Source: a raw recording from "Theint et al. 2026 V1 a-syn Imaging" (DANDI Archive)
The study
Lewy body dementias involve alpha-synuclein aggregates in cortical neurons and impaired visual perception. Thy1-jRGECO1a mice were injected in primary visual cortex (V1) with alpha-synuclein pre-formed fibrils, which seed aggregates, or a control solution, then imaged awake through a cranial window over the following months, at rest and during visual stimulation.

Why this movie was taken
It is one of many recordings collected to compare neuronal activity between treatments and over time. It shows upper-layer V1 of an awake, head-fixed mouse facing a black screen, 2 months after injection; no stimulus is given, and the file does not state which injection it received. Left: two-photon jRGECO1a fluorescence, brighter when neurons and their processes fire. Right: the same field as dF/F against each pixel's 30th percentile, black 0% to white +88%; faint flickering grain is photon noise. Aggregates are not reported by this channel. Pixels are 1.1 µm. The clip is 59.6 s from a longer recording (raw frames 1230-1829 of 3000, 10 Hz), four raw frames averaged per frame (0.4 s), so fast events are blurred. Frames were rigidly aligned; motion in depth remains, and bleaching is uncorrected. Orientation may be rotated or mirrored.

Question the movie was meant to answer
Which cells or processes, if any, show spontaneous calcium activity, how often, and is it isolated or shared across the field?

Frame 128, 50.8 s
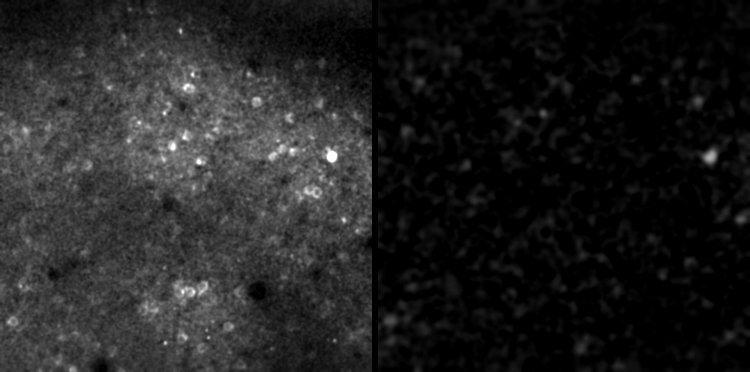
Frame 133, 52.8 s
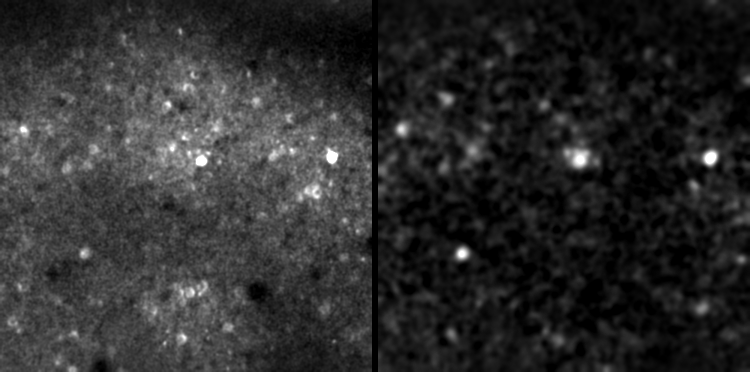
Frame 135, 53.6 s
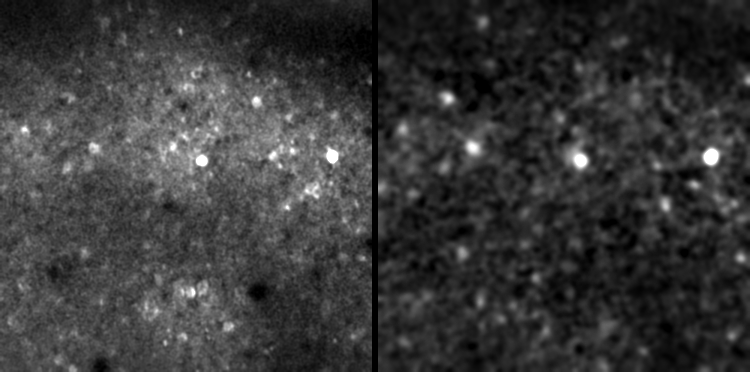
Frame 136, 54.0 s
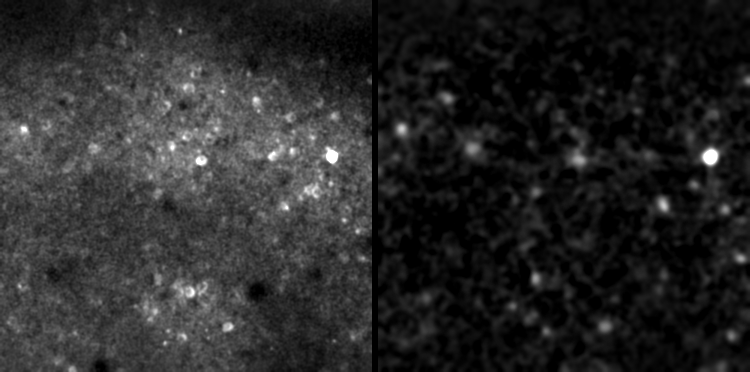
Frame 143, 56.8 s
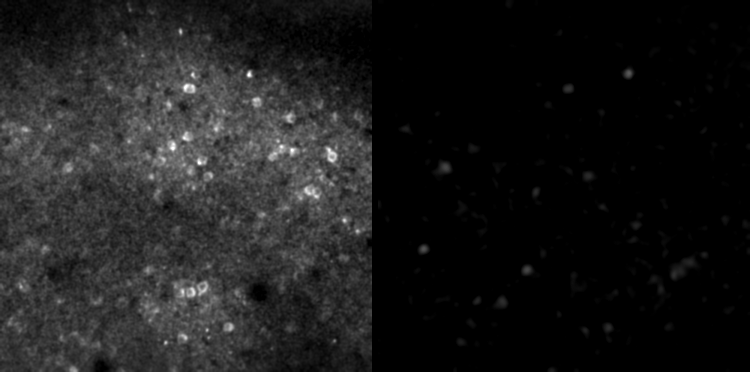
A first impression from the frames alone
The 52.8-54.4 s plateau includes several weaker sites besides the one saturated neuron. Seen: the right-hand ring stays at the top of the dF/F scale, and in the close-ups other compact sites keep fixed positions with it. A right-edge site is raised at 52.4, 52.8, 53.6, 54.0 and 54.4 s, a small site below the ring from 52.8 to 54.4 s, and a lower-right site from 53.6 to 54.4 s. The left-edge cell is raised in the same stretch. They outlast the neuropil peak at 53.6 s and are still visible at 54.4 s in a dark field. Known: most events in this clip last about 0.8 s and the indicator halves in 0.1-0.4 s. Inference: either a small set of neurons shares a persistent state lasting over a second, or a slow depth shift brings new profiles into the plane together. The notes credited the plateau to one cell's own inputs or excitability; this set weakens that reading. The upper resting rings look less distinct in these frames and clearer by 56.0 s, so displacement is a serious rival, although the saturated ring is hard to explain that way.

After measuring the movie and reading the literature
Lingering group glow coincides with an image disturbance
Ten of 169 spots in one recording of a mouse's visual cortex stayed bright together for two seconds or more, but in the same seconds the silent background structure also changed, so the shared glow is probably tissue movement mixed with real firing and is not good evidence of a linked group of neurons.

What could not be tested comes first: there is no depth stack, no running record and no 10 Hz trace, so neither the direction of any tissue shift nor its cause is known.

The observation holds. Between about 52 and 56 s, 10 of 169 sites in this unstimulated visual cortex are in runs of two seconds or more at once. Shuffled timing reached ten in 0 of 2000 trials, the first 119 frames never exceed two, and the excess survives other thresholds. After local neuropil subtraction the right-edge site is raised in frames 131-138, the site below the ring in 133-139, a lower-right site in 135-141 and the left-edge cell in 129-142, with the ring in 132-140; the cluster is noisy.

Is this a linked group of neurons? Structure that never fires changes in the same frames, across all four quadrants, as nowhere else in the clip. The change is reproducible (split-half r 0.46, control maximum 0.18), and quiet profiles lose contrast. Averaging and rigid alignment may have contributed: local shifts rise to 0.17 px and image grain falls, so there was some in-plane disturbance. But blur, gradients and gain explain only 2-3% of the change. A depth shift is the likeliest remainder, by inference. The long-run count follows the change (r=0.87), although the template was built from the plateau itself. A small earlier step at 47-50 s has a small overlap, of different sites.

Several measurements go against displacement alone. Five of ten sites fire outside the episode; 22 sites are raised and none lowered, though sites were chosen for brightening. One cell jumps from 24% to 87% in a frame while the shift changes little; another fades while the shift persists. Real firing is therefore likely part of it. An animal movement that both shifted tissue and accompanied firing would fit, but is untested.

Of five other movies, two show an excess. In the same mouse's other clip 15 of 170 sites overlap with a clear structural change, but there the change also tracks brightness outside the episode (r=0.54), so activity may leak into that measure. Mouse 458 shows 6 of 226 with only a weak change, which keeps a true shared state possible.

The source paper could not be opened. The nearest paper opened describes axial shifts as a confound in awake V1, while noting that somata are less sensitive. Some V1 excitatory cells respond to running even in darkness. The first reader's feared rival is supported, the persistent-set reading is not established, and nothing beyond this instance is new.

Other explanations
1. A persistent set of neurons sharing a state, displacement incidental (about 15%). For: overlap above chance; 5 of 10 sites fire outside the episode; mouse 458 shows overlap with weak structural change. Against: staggered onsets and offsets; mean pairwise r of 12 sites outside the window is 0.03; the 47-50 s overlap has six other members, none shared.
2. Quiet-pixel change is itself weak widespread activity and not displacement (about 8%). For: mean brightness also peaks then, and in rec_16235819 template and brightness correlate outside the episode (r=0.54). Against: landmarks lose contrast and pixels dim; in the main clip that correlation is -0.28.
3. Displacement alone bringing resting profiles into the plane (about 7%). For: 5 of 10 sites have no outside frame above z=5. Against: abrupt pulses, earlier firing of the ring.
4. In-plane distortion, blur or the rigid resampling of shifted frames (about 5%). For: block shifts rise to a median 0.17 px, maximum 0.30, against 0.04 and 0.06 in controls, and high-frequency grain falls from 0.811 +/- 0.009 to 0.744-0.785, so something in-plane did happen. Against: explains 2-3% of the template.

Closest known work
Nearest opened: PMC7318612, Ryan et al. 2020, mouse V1; axial shifts of several microns in behaving mice create apparent signals. Same: z-shift confound in awake V1. Differs: boutons with a vessel reference; it states somata are less affected by shifts of a few microns, which counts somewhat against my reading. Left as new: only this instance in jRGECO1a somata and small sites.
PMC5030095 (opened, passages): 28% of V1 excitatory cells are locomotion-responsive in darkness, 47% with visual stimulation; a possible source of the real firing. Running was measured there.
PMC6181368 (opened, passages): Thy1-jRGECO1a half-decay 110-180 ms by line, so a plateau over a second is not indicator decay.
PMC8643497 (opened, passages): fibril-seeded mice show raised correlation during whisking, not when stationary. Differs: S1, nine months, whisking recorded; treatment here unknown.
PMC9518861 (not opened; abstract only): two-channel correction of motion artefacts.

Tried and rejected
Duplicate frames: none. Large lateral misalignment: whole-frame residuals at most about 0.5 px. Blur, gradient or gain as the source of the template: 2-3% of it. Neuropil spread: local subtraction leaves the plateau. Matching 818 to 819 as a depth reference: no registration peak. Ring-centre filling as a depth test: clipped, and it also fills at frames 98 and 128, so uninformative. 10 Hz traces: not available from four-frame averages.

